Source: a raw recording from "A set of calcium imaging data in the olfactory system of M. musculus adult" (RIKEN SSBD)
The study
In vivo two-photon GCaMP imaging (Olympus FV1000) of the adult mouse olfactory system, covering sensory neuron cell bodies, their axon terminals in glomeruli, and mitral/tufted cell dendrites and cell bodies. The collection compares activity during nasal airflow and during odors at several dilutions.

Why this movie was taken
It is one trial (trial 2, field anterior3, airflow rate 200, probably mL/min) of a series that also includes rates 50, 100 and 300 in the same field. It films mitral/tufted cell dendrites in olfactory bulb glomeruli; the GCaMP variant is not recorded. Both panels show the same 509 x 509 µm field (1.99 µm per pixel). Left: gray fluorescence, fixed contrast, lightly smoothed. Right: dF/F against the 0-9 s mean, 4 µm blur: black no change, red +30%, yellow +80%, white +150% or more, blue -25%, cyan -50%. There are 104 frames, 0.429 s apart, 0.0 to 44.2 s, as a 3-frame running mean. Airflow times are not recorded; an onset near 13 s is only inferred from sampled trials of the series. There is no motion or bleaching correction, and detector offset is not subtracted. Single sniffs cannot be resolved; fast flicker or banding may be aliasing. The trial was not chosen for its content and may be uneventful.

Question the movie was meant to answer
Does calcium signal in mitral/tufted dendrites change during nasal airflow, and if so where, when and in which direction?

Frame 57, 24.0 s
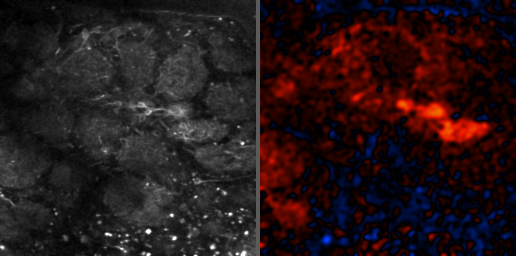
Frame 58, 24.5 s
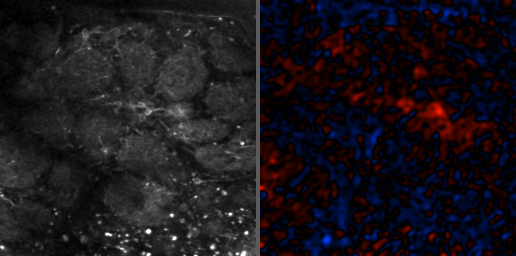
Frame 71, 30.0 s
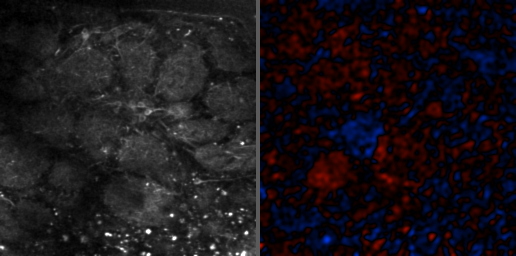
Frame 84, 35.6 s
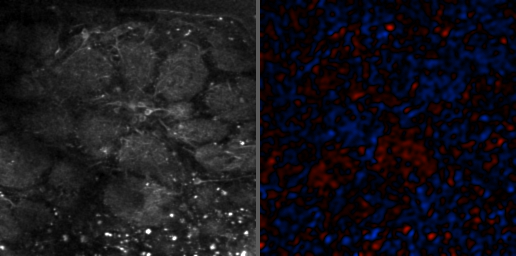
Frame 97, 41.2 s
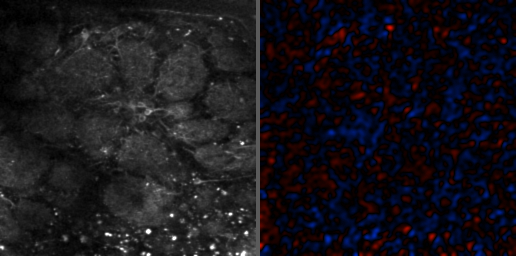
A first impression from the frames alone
Two weak or quickly silenced glomeruli become active in turn, seconds after the main response has ended. Seen: after the collapse near 24.5 s, the dim glomerulus rises to about 10-12% near 28.8 s. The one below the central glomerulus fills to about 8-11% near 32.6 s and is near baseline from about 37 s. Each rise fills its neuropil and stops near its border while the rest of the field is flat. Earlier notes report the same order in three repeat trials. During airflow the dim glomerulus responded weakly, and the other fell to baseline while its neighbours stayed active. Inference: tufts held down during airflow may be released later with glomerulus-specific delays, or breath-driven input may recover at different rates. GCaMP decay cannot explain it, because the strongest tufts cleared within about 1.3 s. The background gives no reason to expect ordered, delayed activity.

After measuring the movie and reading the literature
One glomerulus reliably lights up again after airflow
In all seven recordings of one patch of a mouse's smell centre, one small input unit that responds weakly to air blown through the nose brightens again a few seconds after the main response ends, followed in at least six by a weaker, later rise in a neighbour; the cause is untested.

What is missing comes first. Breathing, airflow timing and sensory input were not recorded, and flow seems to last about 10 s in every movie. Neither the cause of the late activity nor whether it follows the start or the end of airflow can therefore be tested here.

What is seen is clear in the main movie. Most tufts respond strongly to airflow and collapse near 24 s. A dim glomerulus, weakly driven during airflow, reaches a low point at 24.5 s and then climbs to 24% at about 29 s. The glomerulus below the central one follows, reaching 13% at 33 s. Both return to baseline. The rises fill glomerular outlines, surrounding annuli stay under 1%, and correcting the small drift changes nothing.

The dim glomerulus has the largest late rise of 12 measured in all seven movies. The neighbour's rise is twice its baseline maximum in six of seven, but only 3-5% in three movies, and it is lost in baseline noise at rate 300. It ranks second in only two movies: upper-middle and right glomeruli also brighten, sometimes more. The finding is thus better described as one reliable late riser with several weaker ones. The dim glomerulus precedes the neighbour at half-rise in seven of seven, six of them informative, whatever smoothing or region was used. The lag itself varies. All of this is one field and presumably one animal.

The proposed release from suppression is only partly supported. At rate 50 both tufts dip below baseline late in flow and then overshoot. But the dim one is above baseline late in flow in six of seven movies and still rises again; the neighbour's deepest trough comes with its smallest rise; and the most strongly undershooting glomerulus, the central one, never overshoots. Recovering breath-driven input remains a serious rival, since sniffing can mimic offset responses (PMC3610170). Varying stimulus duration, which identified true OFF cells among juxtaglomerular neurons (PMC3578271), is the decisive missing experiment. The rise looks earlier at 50 and 100 than at 200 and 300, but single trials cannot establish that.

The record is silent on this, and the probable paper could not be read. The nearest opened result is OFF activity, with rebound, in mitral/tufted glomeruli after odors in awake mice (PMC13066794). What remains new is airflow as the stimulus and a repeatable order between two neighbours. This is a real but modest new case of a known kind.

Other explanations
1. Sensory input or natural breathing recovering at different rates: about 22%. Cannot be tested; the rise ends again by about 35 s, so a plain return to baseline input is not enough.
2. Slow phase timed from airflow ONSET: about 13%. Flow seems to last about 10 s in every movie, so onset and offset are confounded; needs varied durations. In 50_3 the dim trace turns up from 21.4 s but passes threshold at 23.6 s; the strongest tuft's steepest late fall is at 22.3 s there, so this trial does not decide.
3. Late odor desorption from nose or line: about 5%, untested.
4. Spontaneous fluctuation: under 2% for the dim glomerulus (7 of 7 at similar times); in 300_2 it cannot be excluded for the second.
5. Motion, focus, bleaching, neuropil spill: under 3%. Shift at most 0.5 px, annuli -1.5 to 3.1%, signals return to baseline.
6. GCaMP decay: under 1%; a trough precedes each rise.

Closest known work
Nearest: PMC13066794 (opened, passages). Mitral/tufted dendrites in glomeruli of Thy1-GCaMP6f mice show OFF responses after odor, including rebound excitation after suppression, lasting seconds; release from inhibition is proposed. Same: compartment, glomerular OFF activity, time scale. Differs: odors of 1 or 5 s in awake mice; the passages read give no response to airflow alone and no fixed order of glomeruli.
PMC3578271 (opened, passages): juxtaglomerular OFF responses, shown to follow offset by varying duration. Interneurons and odor; has the control missing here.
PMC3610170 (opened, passages): apparent offset responses in awake mice can come from sniff bursts; supports rival 1.
PMC12506969 (opened, passages): bulb interneuron calcium responses to airflow; no delayed glomerular sequence in passages read.
PMC13116878 (opened, passages): basal glomerular activity partly airflow-driven; not post-flow dynamics.
PMC6596515 (Wu 2017, airflow in the bulb): tried, not in the open collection.
Left as new: airflow as the stimulus, and a repeatable order between two neighbours in one field.

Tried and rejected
Rejected as explanations: motion (frame-wise registration), neuropil spill (annulus), indicator decay, bleaching, duplicate files, dF/F display scaling (gray panel remeasured).
Could the processing have made it? The movie is a single plane with no projection. The 3-frame running mean blurs timing by about 0.4 s and correlates adjacent frames, so it affects onset estimates and the z values of a check, but cannot create a rise of several seconds confined to a glomerulus. The averaged map of four trials was used only for display; counts are per movie.
Withdrawn from my first version: that only these two glomeruli exceed comparison tiles (true in main only), and that rate 50 favours onset timing. Cross-correlation gives dim leading in 7 of 7, but with lags scattered from 1.3 to 6.9 s, so the order is repeatable and the delay is not fixed. A rate dependence is not claimed. Detector offset is not subtracted, and the dim glomerulus is barely brighter than its surround (14.9 vs 14.0), so percentages are not calibrated.

